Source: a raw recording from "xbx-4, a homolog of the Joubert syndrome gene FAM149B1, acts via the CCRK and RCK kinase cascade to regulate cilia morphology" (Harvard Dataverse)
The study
The authors study XBX-4, the worm homolog of the Joubert syndrome protein FAM149B1, in sensory cilia. They filmed GFP-tagged XBX-4 in amphid, phasmid and AWA cilia of wild-type and dyf-18 mutant worms, to make kymographs and measure particle velocities. DYF-18 is the worm CCRK kinase.

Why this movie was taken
It is one of several AWA recordings in the dyf-18 mutant, to be compared with wild type. The deposit includes recordings used for kymographs and ones filed as not moving or discarded; which this is, is not stated, so movement should not be assumed. It shows a live worm head. Grey is XBX-4::GFP, expressed from a gpa-4-derived AWA promoter (inferred from the file name). Dendrites and tissue autofluorescence may also appear; nothing is labelled in the frames. Single plane, one channel (488 nm), full field 512 x 512 px, 0.133 µm per pixel; 232 frames, 0.301 s apart, 0 to 69.5 s. No stimulus is recorded; age, immobilisation and orientation are unknown. Smoothed, fixed contrast with gamma 0.52, no bleach correction; the brightest spots may clip. The stack was probably motion-aligned, so shifting black edges and whole-image jumps or rotations can be artefacts.

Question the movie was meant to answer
In AWA cilia of a dyf-18 mutant, where is XBX-4::GFP, and do any particles move along the cilia; if so, in which direction and how fast?

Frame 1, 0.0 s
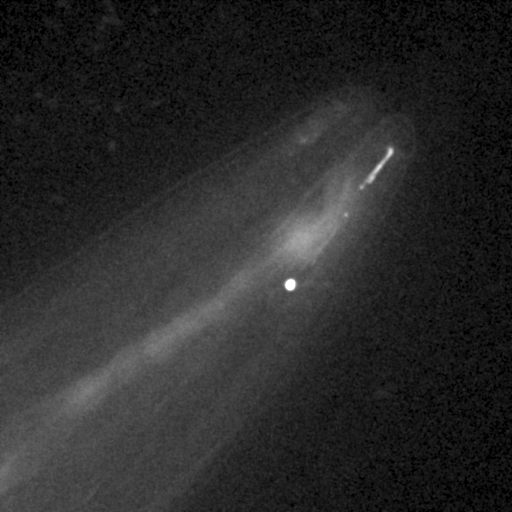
AWA is a pair of olfactory neurons in the worm's head. Each sends a dendrite to the nose, where it ends in a cilium that normally fans into branches embedded in the amphid sheath glia. Intraflagellar transport (IFT) builds and maintains these cilia: kinesin-2 motors carry cargo outward to the tip, and dynein-2 brings it back. In other work, DYF-18/CCRK acts through the MAK-family kinase DYF-5 to limit cilium length and shape AWA's branches, and without DYF-18 cilia become longer [PMC9391949]. The question here is where XBX-4 sits without DYF-18, and whether it travels like IFT cargo or stays put.

In this mutant, XBX-4::GFP is concentrated in a thin, nearly straight segment about 6 µm long just behind the nose, probably an AWA cilium or the part of one that lies in focus. The protein is uneven along it, with a brighter spot at the nose-facing end, which could be the tip or a bend where a longer cilium leaves this plane, and a thicker patch with a small separate dot at the other. No branched fan is resolved, though branches could be dim or out of this plane. Another faint dot lies further back. The intense, clipped round body behind that could be accumulated XBX-4 or an autofluorescent granule; the broad midline glow is probably pharyngeal tissue. One frame cannot show transport, so these spots may be moving or stationary.

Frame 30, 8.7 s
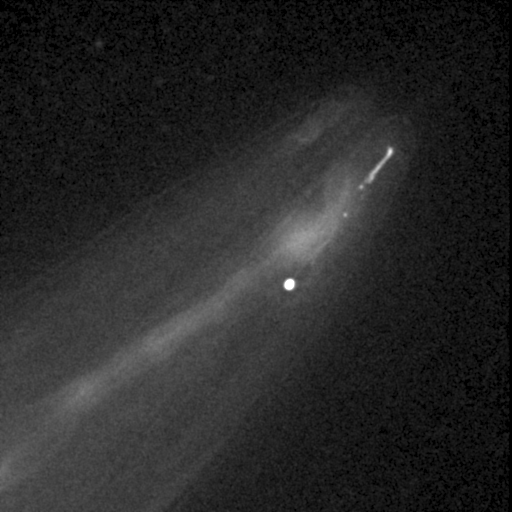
XBX-4 keeps the same distribution in the presumed AWA cilium over these 8.7 s: the bright nose-facing end, the thinner middle and the thicker rear patch with its small dot all persist. The fainter dot further back also stays put, to within the fraction of a micrometre by which the round body shifts too, so the residual offset is probably head motion or alignment. These bright spots are therefore not travelling particles; they look like retained pools, perhaps held at the tip and near the base.

This does not rule out transport. In other C. elegans cilia, IFT trains move at roughly 0.5 to 1.3 µm/s and would cross 6 µm in about 5 to 12 s, so dim XBX-4 trains could pass through the brighter static pool unnoticed at this sampling. Balanced outward and return traffic would also leave the overall pattern steady. No direction or speed can be assigned yet.

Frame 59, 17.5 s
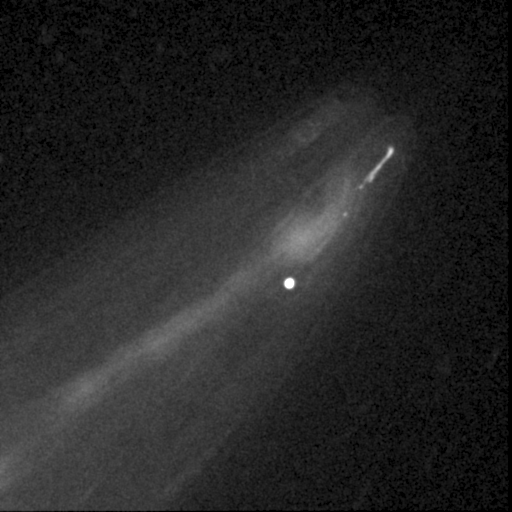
XBX-4 is still held in the same places in the presumed AWA cilium, but there is a first hint that some of it moves through the rear part. Between about 15.7 and 17.8 s a modest brightening, roughly 15 to 25% above the local level, appears first at the small dot behind the patch and then further forward through the patch, covering about 2 µm in 2 s. That is outward and near 1 µm/s, within the range of IFT, but it is a single event only a few times the noise, and a small focus change could mimic it. The nose-facing end, shaft, patch and both dots keep their spacing, so the bright spots themselves do not behave like processive IFT particles. The two dots are dimmer than at 8.7 s, probably partly through bleaching, since the surrounding tissue fades too.

The pool at the nose-facing end has not grown; it is a little dimmer than at the start and is not clipped, so growth is not being hidden. Rapid net delivery without return would be expected to enlarge it, so XBX-4 there is probably either mostly anchored or exchanging in near balance. Whether the sparse traffic comes from losing DYF-18 cannot be told from this animal alone.

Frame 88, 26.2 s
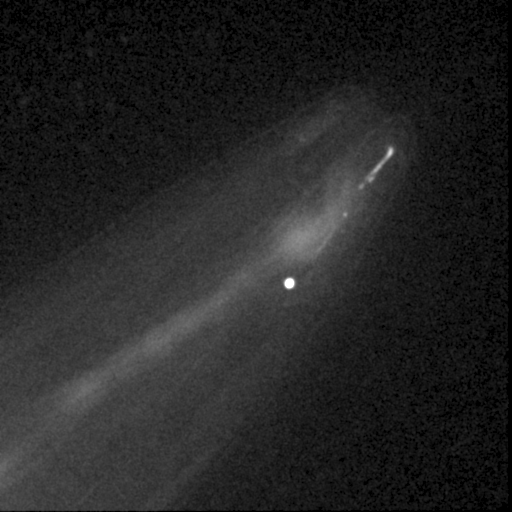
XBX-4 thins out in the rear part of the presumed AWA cilium over this interval. Soon after 18 s the rear patch loses about a fifth of its signal, faster than the shaft ahead of it, and from about 25 s a narrow XBX-4-poor gap begins to open between patch and shaft, roughly 2.3 µm ahead of the small dot. The patch now looks like a short deposit lying beside a fainter line that joins the dot to the shaft. The nose-facing end stays bright and in place, and the small dot holds its brightness after an abrupt drop near 18 s.

This could be XBX-4 moving out of the rear patch with less arriving behind it, or the patch tilting slightly out of focus; no discrete spot is seen carrying the lost signal away. The small dot stays about 1.5 to 1.8 µm behind the patch, and the fainter dot further back is also still in place, so neither is being carried processively. Over 26 s, several IFT transit times, these bright pools have neither travelled nor merged, which favours anchored or slowly exchanging XBX-4 in the pools themselves. Dim trains moving over them remain possible.

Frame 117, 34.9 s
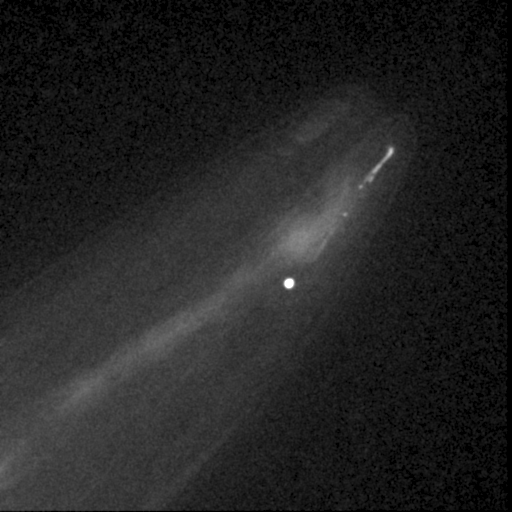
XBX-4 stays in the same pools through 34.9 s, but the gap between rear patch and shaft deepens until its signal is about two thirds of that on either side. The gap stays about 2.2 to 2.3 µm ahead of the small dot, so it is a local shortage of XBX-4, or a place where two pieces of the structure separate in focus, and not cargo crossing the cilium. The patch brightens briefly near 28 s and then fades again without any spot leaving it for the shaft. The small dot keeps its brightness, and the bright nose-facing end does not advance or retreat.

A thin streak beside the pharyngeal glow is a little crisper now and roughly lines up with the faint rear dot and the cilium. It could be the distal AWA dendrite, making that dot a stationary XBX-4 deposit before the ciliary base, but it could equally be the edge of the pharynx. No strong processive XBX-4 cargo has crossed the shaft in this interval; weaker pulses could still be hidden.

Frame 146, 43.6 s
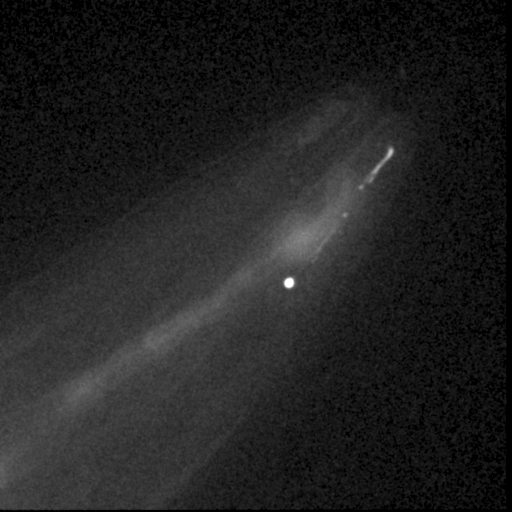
XBX-4 is still held in the same pools in the presumed AWA cilium at 43.6 s. The nose-facing end, rear patch and small dot behind it keep their places, and the XBX-4-poor gap between patch and shaft persists. Relative to the nose-facing end, the two dots shift by less than about 0.3 µm in 8.7 s, or under 0.04 µm/s, more than ten times slower than typical IFT. They are therefore probably tethered or caught in a slowly exchanging deposit. The small dot has not changed in brightness, while the rear patch has faded further, by about a fifth; bleaching accounts for part of this, since head tissue is fading as well.

The streak leading back from the fainter dot still lines up with the cilium and still follows the border of the pharyngeal glow, so an AWA dendrite containing some XBX-4 and a pharyngeal edge remain equally open. Faint fluctuations along the shaft lean slightly outward, toward the nose, but no single track is clear enough to give a speed.

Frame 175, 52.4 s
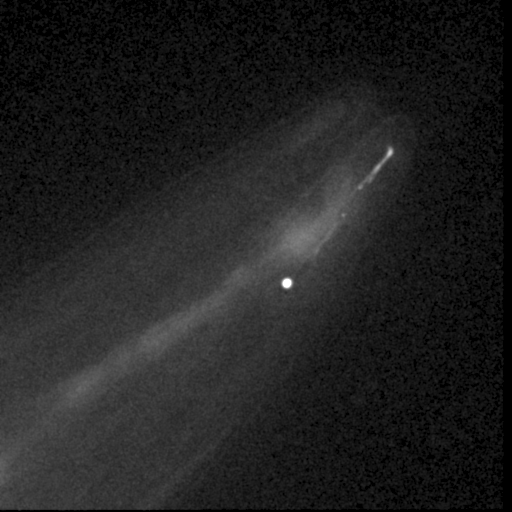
XBX-4 begins to draw back from the rear of the shaft over this interval. The shaft's rear edge, where it borders the XBX-4-poor gap, shifts outward by about 0.3 to 0.5 µm, a slow change of roughly 0.05 µm/s, while the pool at the nose-facing end keeps its place. The rear patch fades by another fifth, and the fainter dot further back fades by about a quarter without moving along the line; the small dot just behind the patch holds its brightness. Bleaching and a shift in focal plane probably explain the fading, since the nose outline and pharyngeal edge changed sharpness over the same interval. The moving shaft edge fits slow outward depletion of XBX-4 better than uniform bleaching, but a slight tilt could also shift it.

The streak behind the fainter dot still follows the border of the pharyngeal glow, so dendrite and pharyngeal edge remain about equally likely. Faint fluctuations along the shaft still lean outward, but none forms a track clear enough to follow from end to end.

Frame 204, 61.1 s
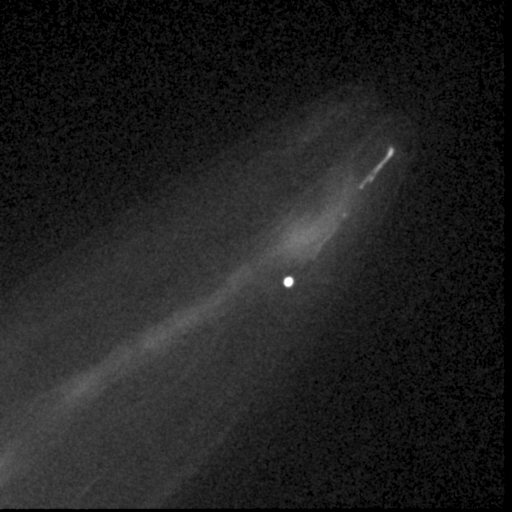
XBX-4 now shows visible outward redistribution in the presumed AWA cilium. From about 57 to 60.5 s a dim gap in the XBX-4 signal travels along the front half of the shaft toward the nose-facing end, covering a little over 1 µm, and from about 59 s a second gap leaves the region of the rear patch in the same direction. Both move at roughly 0.3 to 0.4 µm/s. A travelling gap implies that XBX-4 is being carried outward in a stream, with a break in supply moving along with it. Meanwhile the nose-facing end, small dot and fainter dot keep their mutual spacing to within about 0.2 µm, so the gaps are not caused by the whole head shifting. A focal plane sweeping along a tilted cilium is a weaker alternative, since the gaps are well under 1 µm wide.

The rear patch recovers slightly in the last seconds, which could be new XBX-4 arriving behind the second gap or a return to focus. The pools at the two ends still look anchored or slowly exchanging, so only part of the XBX-4 here is mobile. The streak behind the fainter dot follows the border of the pharyngeal glow, and its identity remains open.

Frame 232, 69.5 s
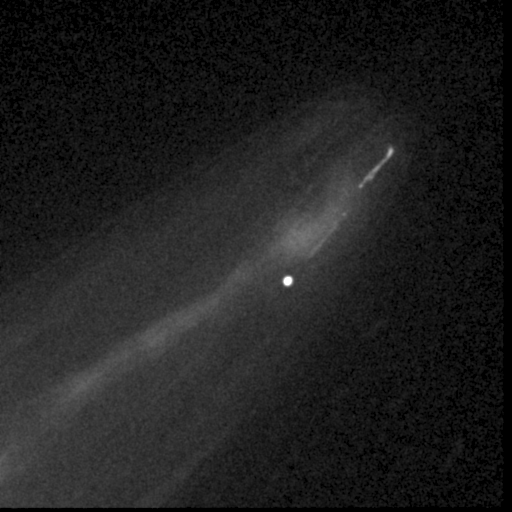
XBX-4 is moving outward along the presumed AWA cilium as the recording ends. The gap that left the rear patch at about 59 s crosses the shaft in these 8 s, from roughly 2.5 to 5 µm ahead of the small dot, and stops being resolved against the bright nose-facing end. Its average speed is about 0.3 µm/s, and its signal is about a third or more below the stretches on either side. A continuous XBX-4-bearing stretch follows behind it, so the shaft is refilled from the rear. This fits cargo carried outward by slow anterograde IFT with a lull in loading; it is at or below the slow end of IFT speeds in other C. elegans cilia. No return movement is seen. The dots and the nose-facing pool keep their spacing throughout, which argues against head motion; a tilt sweeping through focus is possible but would be expected to change a broader region.

The pool at the nose-facing end does not grow, and fades about as the surrounding tissue does, so delivery there is probably small, balanced by loss, or offset by bleaching. The streak behind the fainter dot has become gradually sharper while still following the border of the pharyngeal glow, so it could be either a distal AWA dendrite or a pharyngeal edge. Whether loss of DYF-18 slows this movement, or explains the lack of a visible branched fan, needs wild-type AWA.

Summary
AWA is an olfactory neuron whose dendrite ends in a cilium at the nose. IFT motors build and maintain the cilium, and in other work DYF-18/CCRK acts through DYF-5 to limit cilium length and shape AWA's branches [PMC9391949]. In this dyf-18 mutant, XBX-4::GFP occupied a nearly straight line of about 6 µm, probably one AWA cilium or its in-focus part, from 0 to 69.5 s. XBX-4 was brightest at the nose-facing end, thinner along the shaft and thicker toward the rear, with a small dot just behind and a fainter dot about 4 µm further back.

These pools kept their spacing to within about 0.2 µm, so they are anchored or exchange slowly. Between them XBX-4 was not static. A weak outward brightening may have crossed the rear patch at 16 to 18 s; a gap opened between patch and shaft from about 25 s and held its place until the late forties; and from 57 to 69 s two XBX-4-poor gaps travelled outward along the shaft. Everything also dimmed, the shaft by more than half and head tissue by about half, so bleaching contributes, with some focus change.

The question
This movie answers largely. XBX-4 lies along the presumed AWA cilium, with its brightest pool at the nose-facing end and more near the probable base. Some of it moves: the clearest track, from 59 to 69 s, runs outward toward the nose at about 0.3 µm/s, and a shorter one before it is similar. These tracks are gaps in the signal rather than bright particles, so they report the speed of a stream and not of one counted train. No inward movement was found. In the first 17 s there was no sustained traffic; repeated pulses of about a fifth of the local signal would have been detected, but weaker ones could be missed. Two other dyf-18 recordings show many clear outward tracks at about 0.3 to 0.5 µm/s, which supports reading the gaps as transport. One wild-type recording shows outward movement near 0.7 to 0.8 µm/s, suggesting slower transport without DYF-18, but a few animals cannot establish that.

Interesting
1. Outward movement was seen most clearly in the last 12 s, as gaps. It could be a lull in loading of XBX-4 onto IFT trains, or earlier traffic may have been too even to resolve. A focal sweep along a tilted cilium is less likely because the gap is narrow and the dots stay put. Confidence in outward movement is moderate to high, in its cause low. Imaging an IFT marker alongside XBX-4 would tell.

2. XBX-4 stays enriched at the nose-facing end for 70 s without growth. The signal there is not clipped, and it fades by about 40%, less than the shaft. It could be anchored there, or delivery and return could balance. The end could be the tip, or a bend, since in two other dyf-18 recordings the cilium turns back near the nose. I am confident of the persistence, not the mechanism. Bleaching the pool and measuring recovery, with a z-stack, would separate these.

3. The rear patch sits slightly to one side of the line joining shaft and small dot, clearly so from about 22 to 60 s. It could be a short branch, a second overlapping process or a side deposit. Confidence is low to moderate. A z-stack with a membrane marker, in wild type and mutant, would tell.

4. The fainter dot stays in line with the cilium, and the streak behind it sharpens gradually along the border of the pharyngeal glow. It could be XBX-4 held in the distal dendrite, or tissue autofluorescence. Confidence is low. A dendrite marker, a transition-zone marker and a worm without GFP would test it.

